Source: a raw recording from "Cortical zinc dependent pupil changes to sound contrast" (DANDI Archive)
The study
The authors play background sounds of equal mean level but low or high contrast (narrow or wide spread of sound levels) to awake head-fixed mice, image auditory cortex and film the pupil. They test whether contrast changes pupil diameter and whether this depends on synaptic zinc, using the chelator ZX1 or ACSF vehicle, and mice lacking the zinc transporter ZnT3.

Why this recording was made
It is one of many trials, not chosen for what it shows: a baseline trial before any chelator in a ZnT3 wild-type female, 45 days old. Two-photon imaging of right auditory cortex, 5 frames/s; viral GCaMP6f (CaMKII promoter, mainly excitatory neurons) brightens as calcium rises with firing. Left: fluorescence. Right: dF/F against each pixel's 25th percentile, -5.9% (black) to +39.1% (white); field-wide mottling there can be depth shift, not firing. No sound 0-4 s; random chords (5-52 kHz) at high contrast (40-70 dB) 4-14 s, low contrast (50-60 dB) 14-24 s; then silence to 33.8 s. Motion-corrected by the authors, smoothed over three frames. Scale not recorded; orientation uncertain; no pupil trace supplied.

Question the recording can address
Does fluorescence in individual cells or across the field change during the trial, and if so when and where relative to the sound periods?

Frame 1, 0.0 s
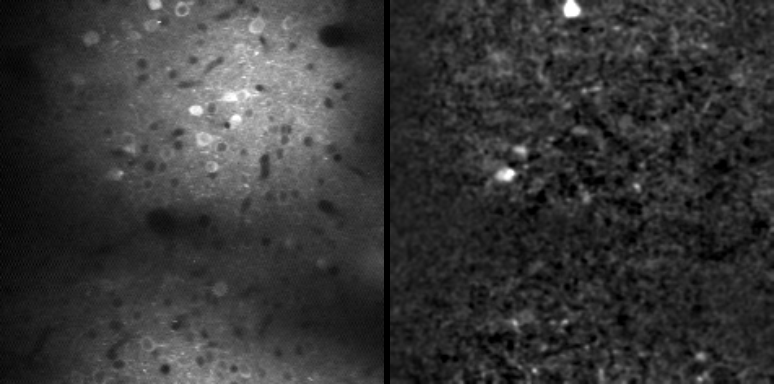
The tissue is auditory cortex of an awake mouse, where excitatory neurons sit in a dense mesh of dendrites and axons. GCaMP6f labels many of them: ring-shaped somata have sensor in the cytoplasm but little in the nucleus, while filled ones may be cut off-centre or have sensor in the nucleus too. Fine processes give the neuropil its diffuse glow, and the round and elongated dark gaps are probably unlabelled cells and blood vessels; the broad dim band may lie under surface vessels.

When a neuron fires, calcium enters through voltage-gated channels, and the sensor turns brief spikes into a signal lasting a few hundred milliseconds or more. Cortical neurons are known to adjust their gain to sound contrast, and zinc released with glutamate at ZnT3-containing synapses can modulate this. Here, with zinc signalling intact and no chelator, the trial asks how activity follows high- and then low-contrast chords.

No sound is playing yet, but the network is not silent. A ring-shaped neuron at the field's edge and another soma beside the dim band stand well above their own baselines, with a weaker neighbour next to the latter, so activity is sparse and probably spontaneous. Several of the brightest somata show no dF/F rise, so their brightness probably reflects sensor level or resting calcium rather than current firing.

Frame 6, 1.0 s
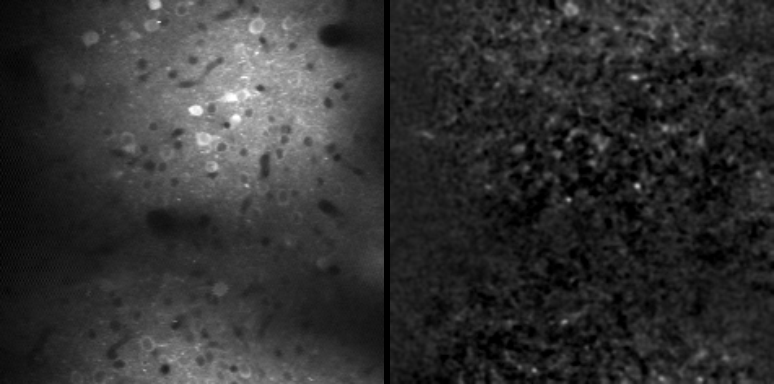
The two active neurons are returning toward baseline before any sound has begun. The soma beside the dim band loses most of its signal by about 0.4 s and merges with its surroundings by 0.6 s. The ring-shaped neuron at the field's edge fades more gradually and is still faintly raised at 1.0 s. Such decay would fit firing that has stopped or slowed, with pumps and exchangers clearing calcium while GCaMP6f releases it. The three-frame smoothing blurs the exact rates.

Small spots and short process segments in the neuropil brighten around 0.2–0.4 s, and most then fade. They could be local calcium in dendrites or axonal boutons, but the focal plane may also have moved: a capillary-like gap that was broken at the start now looks continuous. That weakens the earlier reading of spontaneous firing, because a depth shift could account for part of the somatic loss. No new soma shows a strong rise.

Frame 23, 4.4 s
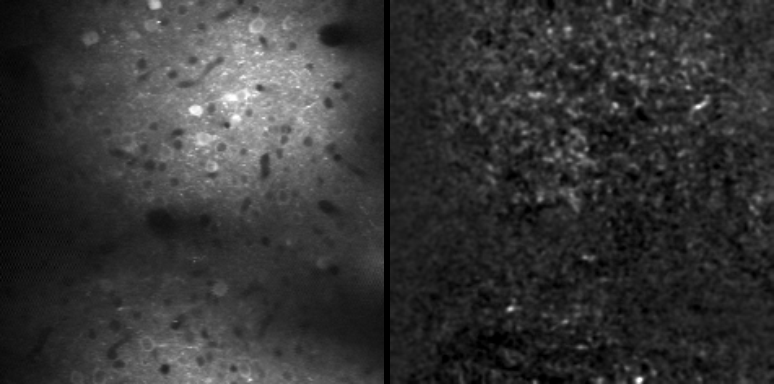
Through the rest of the silence the network stays quiet: no soma shows a strong transient. Only isolated spots and short segments brighten, including a branching process near the lower edge at about 2.8–3.2 s and a compact spot in the lower tissue at 3.6–4.2 s, possibly local calcium in dendrites or boutons.

The high-contrast chords bring an abrupt change. A compact structure just outside a ring-shaped neuron at the lower edge, smaller than most somata, is at baseline at 3.6 s and nearly 20% above it by 4.2 s. Sound-driven firing could do this in a dendrite or grazed soma. The rest of the tissue behaves differently: the field brightens by about 3% between 3.8 and 4.4 s and the upper neuropil rises in patches, but several bright somata, including the large one below the central cluster, dim and lose their outlines while fine processes sharpen. Firing alone would not explain that combination, so the focal plane has probably shifted. Sounds are known to trigger whole-body twitches in head-fixed mice (PMC13326863), so the mouse may have moved. The edge structure may also have come into focus; its timing fits an auditory response without proving one. No whole soma is clearly recruited.

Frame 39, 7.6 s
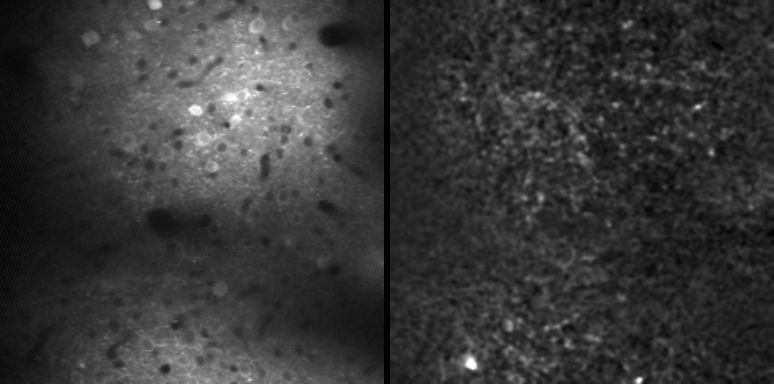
Two neurons in the lower tissue become active one after the other, the first clear somatic transients since the chords began. The first is faintly raised at 6.0 s, strong at 6.6–7.0 s with a dimmer centre, as expected where the nucleus holds little sensor, and down to less than half its peak by 7.6 s. A second soma, nearer the lower edge, starts rising around 6.4 s and is strongest at 7.6 s, about 50% above baseline. Each rise is confined to one cell body while its neighbours stay put, so bursts of spikes explain them better than a depth shift.

Both start about 2 s or more after sound onset, so neither is an onset response. Particular chords may have driven them, since cortical neurons are often frequency-selective, but spontaneous firing could do the same, and one trial cannot separate these.

The compact structure at the lower edge sags to about 9% by 6.2 s and rises again to about 20% near 7.4 s. It never returns to its pre-sound level, and this second rise suggests activity as well as focus. The upper neuropil's patches fade only slowly, several staying in the same places, which fits a lingering depth offset. The network shows no broad recruitment.

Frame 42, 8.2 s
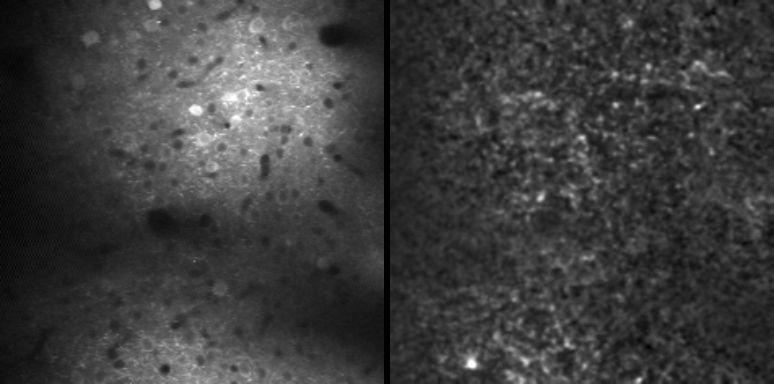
The active neuron near the lower edge passes its peak: its signal is strongest at about 7.8 s and has lost nearly a third by 8.2 s, leaving a smaller bright core. Its firing has probably slowed or stopped while the high-contrast chords continue, so this looks like a discrete burst rather than a response sustained by the sound. The compact structure at the field's lower edge dims too, but stays well above its pre-sound level.

Meanwhile a thin, winding process in the upper tissue emerges along its whole length over about 0.6 s, beside a straighter process that was already faintly raised. Calcium entering a dendrite or axon as it fires could do this, but so could the process drifting into focus. Drift probably contributes, because the capillary-like gap thins in its middle again, several ring-shaped cells in the lower tissue lose definition and the lower neuropil becomes more mottled at the same time. No new soma shows a strong rise, so population recruitment remains absent.

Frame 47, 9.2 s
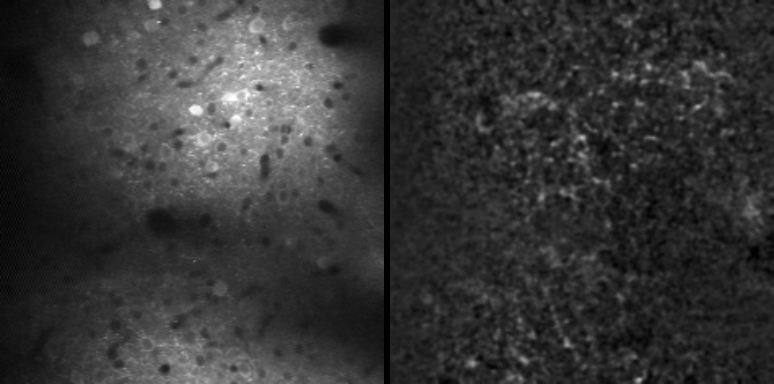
The last clearly active neuron, near the lower edge, goes quiet: its remaining core fades steadily from 8.2 s and is barely above baseline by 9.0–9.2 s. With no second rise during this time, it has probably stopped firing, and the roughly one-second tail reflects calcium clearance and sensor unbinding. The high-contrast chords are still playing, which strengthens the reading of a discrete burst.

The winding process in the upper tissue holds its signal until about 8.8 s, then weakens only slightly. One brief burst would probably have decayed more, so either it keeps firing or it remains shifted into focus. Focus is changing again: ring-shaped cells in the lower tissue regain their outlines as the mottling there subsides, and neuropil on one side of the upper tissue darkens. A diffuse patch strengthens at the field's edge beside the dim band, but it has no cell outline and a dark spot appears next to it, so tissue displacement is at least as likely as local activity. No new soma is recruited.

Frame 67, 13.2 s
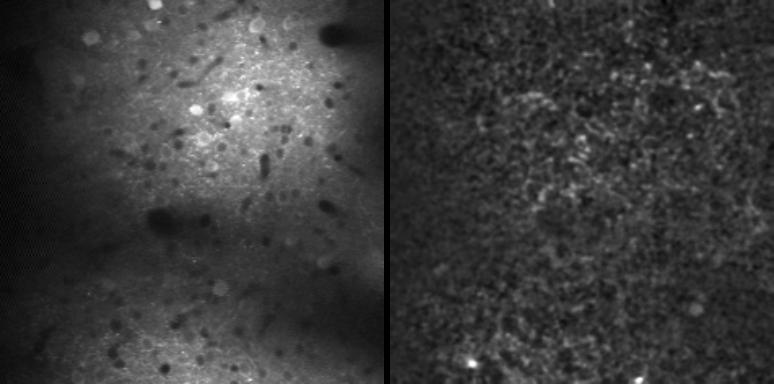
The neuron near the lower edge that had just gone quiet fires again and becomes the interval's most persistent signal. It flickers at 9.6 s, is clear by 10.6 s, peaks near 11.6 s and is still bright at 13.2 s in the same place as before, outlasting a single brief burst, so calcium is probably being replenished by repeated firing. The bright area is a little smaller than at 7.6 s, so only part of the cell body may be in the focal plane.

At 11.6–12.0 s, three separate spots light up in the upper tissue; by 12.6 s two are gone and the third is a faint patch, suggesting brief dendritic or bouton events. More structures then join singly: two spots at the lower edge near 12.4 s, a faint soma below the dim band that peaks at 12.6–12.8 s, and another soma in the shaded lower tissue, which climbs from about 12.4 s to roughly 9% by 13.0 s. The compact structure at the lower edge, weak near 11.2 s, returns to about 24%.

The winding process and the edge patch have faded by 11.2 s. Mottling returns from about 13.0 s in similar places, as the capillary-like gap rejoins and central somata blur. This favours recurring depth shifts over sustained input. Late in the high-contrast chords, activity remains sparse, without broad recruitment.

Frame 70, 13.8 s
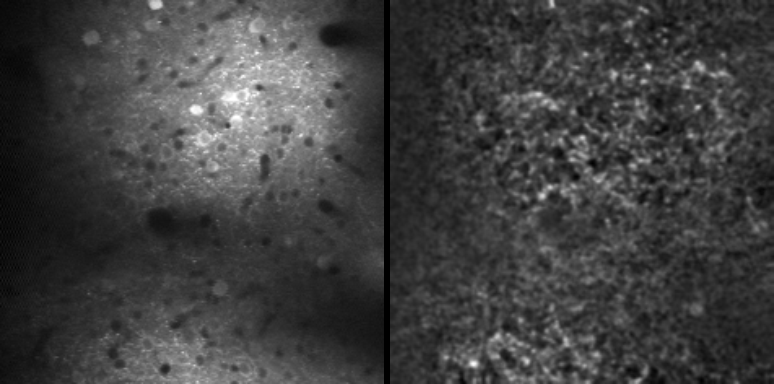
Several focal cell signals weaken while the high-contrast chords are still playing, but one holds. The active neuron near the lower edge stays at about 26% to 13.6 s and then weakens to a small core. The compact structure at the lower edge falls from about 24% to 10% between 13.2 and 13.8 s, and the faint soma below the dim band stays at about half its peak. Their firing has probably slowed, leaving calcium to be cleared, but the tissue is also moving, so part of the loss could be structures leaving the focal plane. The soma in the shaded lower tissue does not follow: it stays faintly raised at 8–9%, so it is probably still firing.

The neuropil becomes steadily more mottled in both bright regions, with bright specks beside new dark ones, and the field brightens by a further 1–2%. At the same time the capillary-like gap breaks again and a ring-shaped cell sharpens in the central cluster. Increased synaptic input would not by itself change what is in focus, so displacement remains the better explanation. Because the change was under way by about 13 s, before the switch to low contrast at 14 s, that switch cannot have started it.

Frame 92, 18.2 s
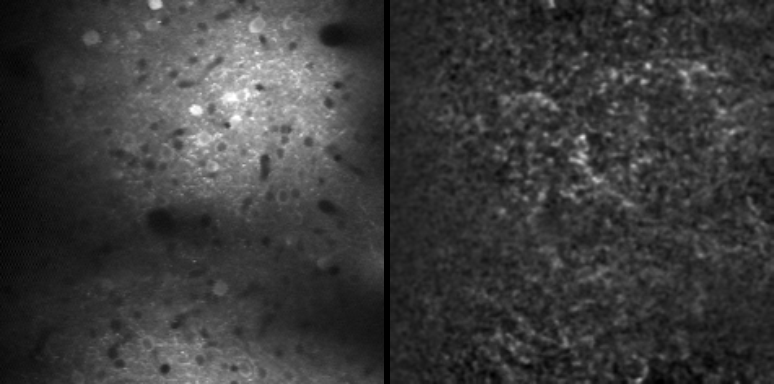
The switch to low contrast at 14 s brings no broad rise or fall across the network; the field keeps the brightness it had gained just before. The coarse mottling has partly subsided by 14.6 s, leaving a stable pattern of fine processes. Beside the central cluster, a winding process and a straight continuation strengthen until about 16.0 s, stay bright to 17.4 s and weaken by 18.2 s. Repeated firing could keep calcium raised that long, but many scattered segments hold steady and then fade alongside it, so a sustained depth offset that is now relaxing is at least as likely.

Two signals are more local. The neuron in the shaded lower tissue stays raised across the switch, strongest near 16.0–16.4 s, and sinks almost into its surroundings by 18.2 s, so its activity spans both contrasts. At the lower edge, the compact structure beside the ring-shaped neuron keeps fluctuating: it drops to about 4% at 15.4 s, recovers to about 21% at 16.4 s and is weak again by 18.2 s, when a faint arc above it stands out. Such swings fit bursts of firing, although refocusing may shape them. Neither signal is time-locked to the switch.

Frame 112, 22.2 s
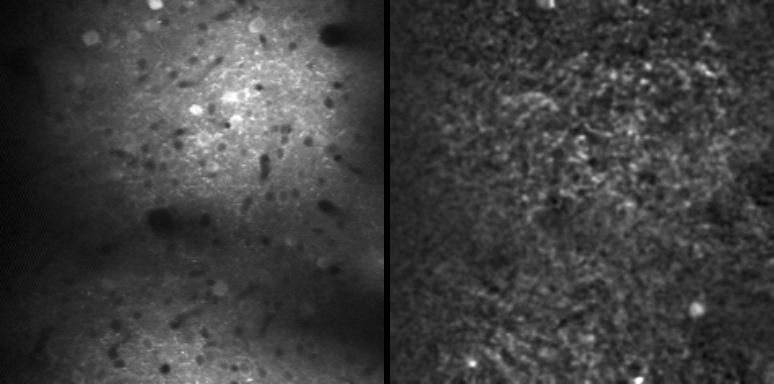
Late in the low-contrast chords, a few lower-tissue structures become active separately, while the wider network shows no coordinated change. The neuron in the shaded lower tissue recovers from its dip at about 18.2 s, is clear again by 19.6 s and reaches its highest level so far, close to 20% above its surroundings, by 22.2 s. Its compact outline and rise over several seconds fit repeated firing that keeps replenishing calcium, and its neighbours do not rise with it. The compact structure at the lower edge brightens again by 18.6 s and fluctuates upward to about 40% at 21.8 s, twice its level at sound onset. The neuron near the lower edge that fired during high contrast returns more weakly at 21.6–22.2 s. Two small signals, one beside the dim band and one at the field's edge, come and go together around 20 s; they may be local calcium or structures moving into focus.

These onsets are scattered and come seconds after the contrast switch, so they may reflect particular chords or spontaneous firing. In the upper tissue, the winding process and mottling subside at 21.6 s and return together at 22.2 s in much the same places, again favouring depth shifts over sustained input.

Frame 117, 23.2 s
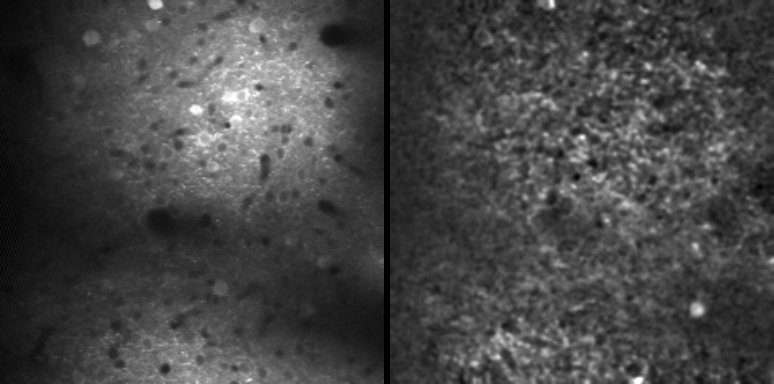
The neuron in the shaded lower tissue keeps its raised calcium through to 23.2 s, some 4–5 s after its last dip. It barely changes while the surrounding neuropil does, which supports repeated firing over a passing depth shift. The compact structure at the lower edge also persists, rising to about 36% by 23.2 s. By contrast, the other active neuron near the lower edge is clear until 22.4 s and then sinks into the mottling by 22.8 s, so its second spell of firing was brief. Two more small signals emerge around 22.8–23.0 s, one beside the dim band and one at the field's edge, in the same places as the pair near 20 s; they may be local calcium or structures moving into focus.

From 22.6 s the neuropil grows more mottled in both bright regions, with new dark spots beside bright ones, while ring-shaped cells and narrow gaps in the lower tissue lose definition. The field brightens with it, to almost 9% above its pre-sound level. Tissue displacement again explains that mixture better than increased input. It begins before the low-contrast chords end at 24 s, so sound offset cannot have caused it.

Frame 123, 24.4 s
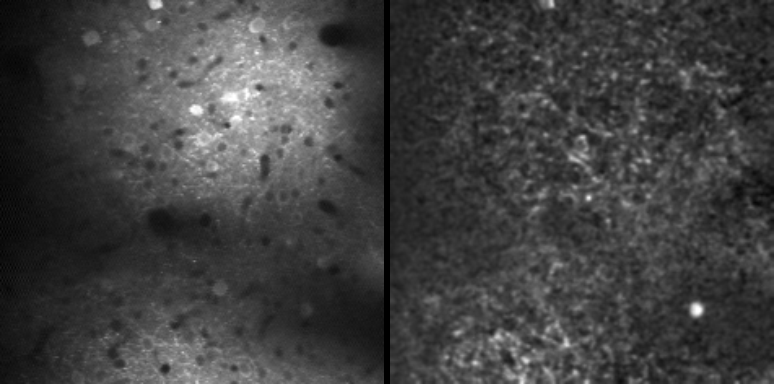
Several signals change as the low-contrast chords end. The neuron in the shaded lower tissue raises its calcium further: it stays moderately bright to 23.8 s, then becomes clearly stronger by 24.0 s and remains so at 24.4 s, with its soma now faintly visible in raw fluorescence too. Additional spikes probably add calcium faster than it is cleared. Auditory cortex is known to contain offset-responsive neurons, but this cell was already active, smoothing blurs the onset, and some refocusing may contribute, so one trial cannot show that silence drove the rise.

The compact structure at the lower edge does the opposite. It eases from about 36% at 23.2 s to 26% at 23.8 s, is still about 20% up at 24.0 s, and falls to 7% by 24.4 s. It appeared within 0.4 s of sound onset, so it is the best candidate here for sound-driven activity, although a focus change could still contribute.

The field's brightness and mottling hold until about 24.0 s and then ease, leaving fine processes beside the central cluster that themselves weaken by 24.4 s. Loss of auditory input could do this, but the image regains some of its pre-sound detail in step, so a relaxing depth shift probably explains much of it. No group of somata responds together.

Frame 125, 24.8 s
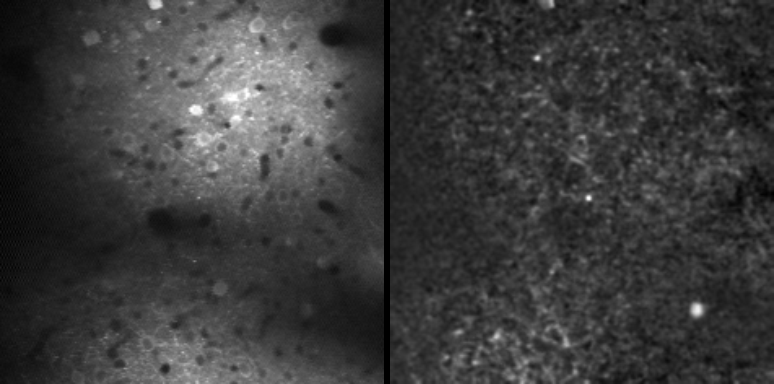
The neuron in the shaded lower tissue stays strongly active into the silence, so it does not depend on continuing sound; it is only slightly dimmer by 24.8 s. The compact structure at the lower edge, in contrast, is almost at baseline by 24.6 s and gone by 24.8 s. A fall completed within about 0.8 s of sound offset fits firing that stops with the chords and calcium then being cleared, or the structure leaving focus.

Two tiny, round signals stand out from the neuropil. One, between the central cluster and the dim band, was already present at 24.4 s and holds; the other, in the upper tissue, emerges at 24.6 s and is brighter at 24.8 s. Both are far smaller than somata, so they are probably calcium in boutons, spines or dendrites seen end-on, though fine structures moving into focus could look the same.

The neuropil dims steadily and the winding process weakens. Loss of auditory input plus sensor decay could produce this soon after sound offset, but several ring-shaped cells become sharper at the same moment, so returning focus probably contributes. No group of neurons responds together to the silence.

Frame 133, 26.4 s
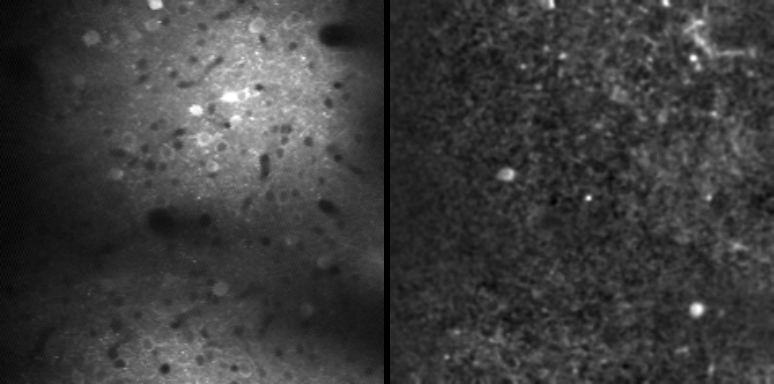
Activity in the silence stays confined to individual cells, and one neuron returns about 2 s after the sound ended. The soma at the upper tissue's margin, above the dim band, occupies the same place as the one active beside the band at the start of the trial. It reappears at 26.2 s and is stronger at 26.4 s, when its body also stands out in raw fluorescence. That local rise fits spiking, and it comes too late for a prompt offset response; its early activity shows that it can fire without sound. The neuron in the shaded lower tissue stays bright throughout, so it is probably still firing.

At 26.4 s a branched process beside the dark vessel near the upper edge brightens abruptly along several segments, with compact spots close by. Calcium spreading through a dendrite could do this, but refocusing is possible because the neuropil texture changes around the same time.

Of the two tiny signals, the upper one fades by about 25.6 s while the other holds steady, suggesting sustained local calcium or a fine structure held in focus. The lower neuropil's mottling subsides by 26.2 s.

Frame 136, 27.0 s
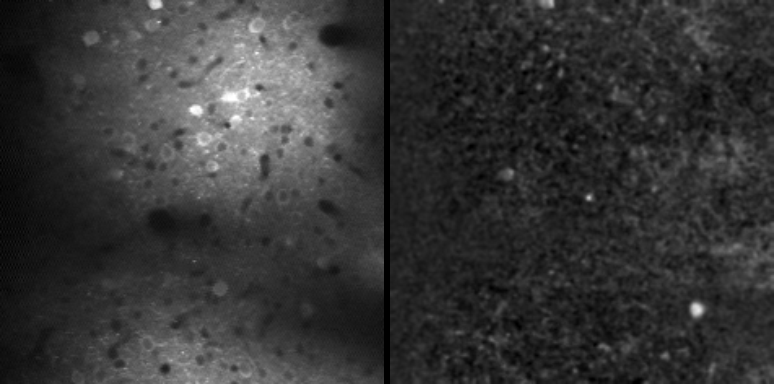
The neuron at the upper tissue's margin is already coming down: its soma is bright at 26.4 s, dims at each step and is only faintly raised by 27.0 s. That fits a short burst, with calcium now being cleared. The neuron in the shaded lower tissue barely changes, so it is probably still firing 3 s into the silence. The two cells therefore follow different time courses rather than sharing one response to sound offset.

The branched process beside the dark vessel holds until 26.6 s, then loses its side branch by 26.8 s, leaving only a faint main segment at 27.0 s. Its neighbouring spots fade with it. A brief dendritic calcium event could end this fast, but ring-shaped somata sharpen and the upper neuropil dims over the same 0.4 s, so refocusing probably contributes and may explain much of it. The tiny spot above the dim band persists, slightly weaker, and no new soma is clearly recruited.

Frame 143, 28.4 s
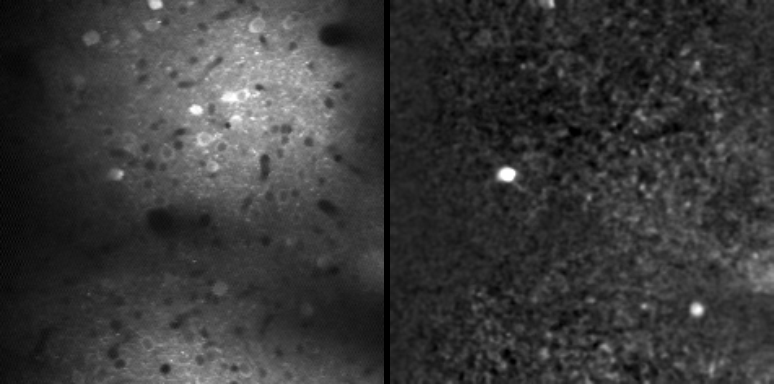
The neuron at the upper tissue's margin fires again, far more strongly than before, more than 3 s into the silence. Its soma rises slightly at 27.2 s, passes the top of the dF/F scale by 27.4 s and peaks near 74% at 27.6–27.8 s, as thin processes attached to it light up, clearest at 27.6 s. These are probably proximal dendrites: back-propagating spikes are known to open calcium channels there. The cell therefore probably fired a strong burst. By 28.4 s the processes have dimmed while the soma is still above 60%, as expected if thin dendrites clear calcium faster, although focus may contribute. So late an onset looks spontaneous rather than a prompt offset response.

The neuron in the shaded lower tissue holds its level, so it is probably still firing. Another soma in the lower tissue brightens weakly at 27.6–28.0 s and fades, a second sign that cells fire singly. The tiny spot above the dim band fades after 27.6 s. From 28.0 s the neuropil grows mottled, with bright processes beside dark ones, again suggesting a depth shift rather than network recruitment.

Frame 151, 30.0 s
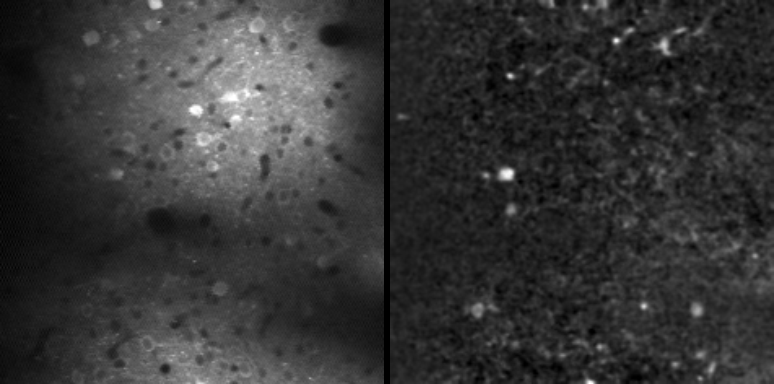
Two more neurons light up almost together 5 s into the silence. One lies between the upper-margin cell and the dim band: faint at 29.0 s, intense with a thick process and a thinner side branch at 29.2–29.4 s, and only weakly raised by 29.8 s. The other, by the upper dark vessel, shows a compact body with processes leaving it; it starts in the same 0.2 s, peaks at 29.4–29.6 s and is fading by 30.0 s. Each pattern fits a burst whose spikes invaded proximal dendrites.

Branched processes near the lower edge and at the field's margin brighten from about 28.8 s, and a lower-tissue soma and a cell at the lower edge rise weakly. Near-synchronous firing could do this, but movement into another plane is a serious alternative: by 29.6–29.8 s different segments show near the vessel, and a faint cell body stands where a lower process had been. Refocusing may therefore also have sharpened and shortened these transients.

The upper-margin neuron is fading from saturation, and the shaded lower neuron dims too, fitting reduced firing with some focus loss. This is the trial's most widespread set of cellular signals so far, yet too late for a prompt offset response.

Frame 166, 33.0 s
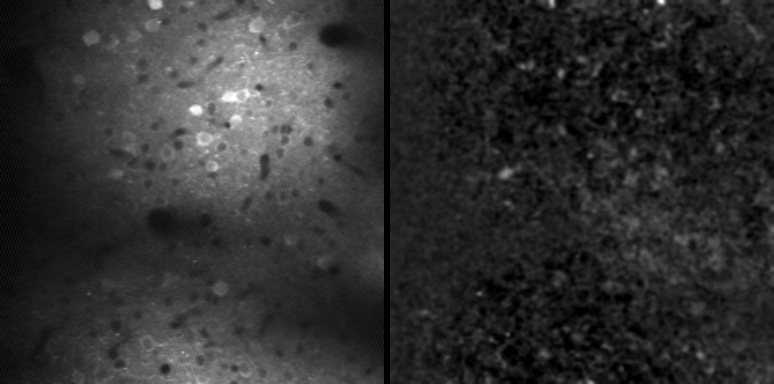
The network returns to sparse activity in the silence, with active neurons dropping out at different rates. The branched processes beside the upper vessel are largely gone by 30.4 s, together with a tiny spot beside the shaded lower neuron. So abrupt a joint loss fits returning focus at least as well as calcium clearance. The neuron between the upper-margin cell and the dim band has faded by about 31 s, as has a soma in the lower tissue.

The upper-margin neuron drops from about 30% to 20% by 30.4 s and then stays on a plateau until 32.4 s, about 5 s after its strong burst. GCaMP6f normally decays much faster, so further spikes probably kept replenishing its calcium. A second drop, to about 12% by 33.0 s, coincides with coarser neuropil mottling and a smeared soma in raw fluorescence, so movement out of focus probably contributes. The shaded lower neuron instead dims gradually throughout and is barely raised by 33.0 s, probably as its firing slows.

A faint diffuse neuropil rise near the dim band could be synaptic input or a depth shift; no new soma is clearly recruited.

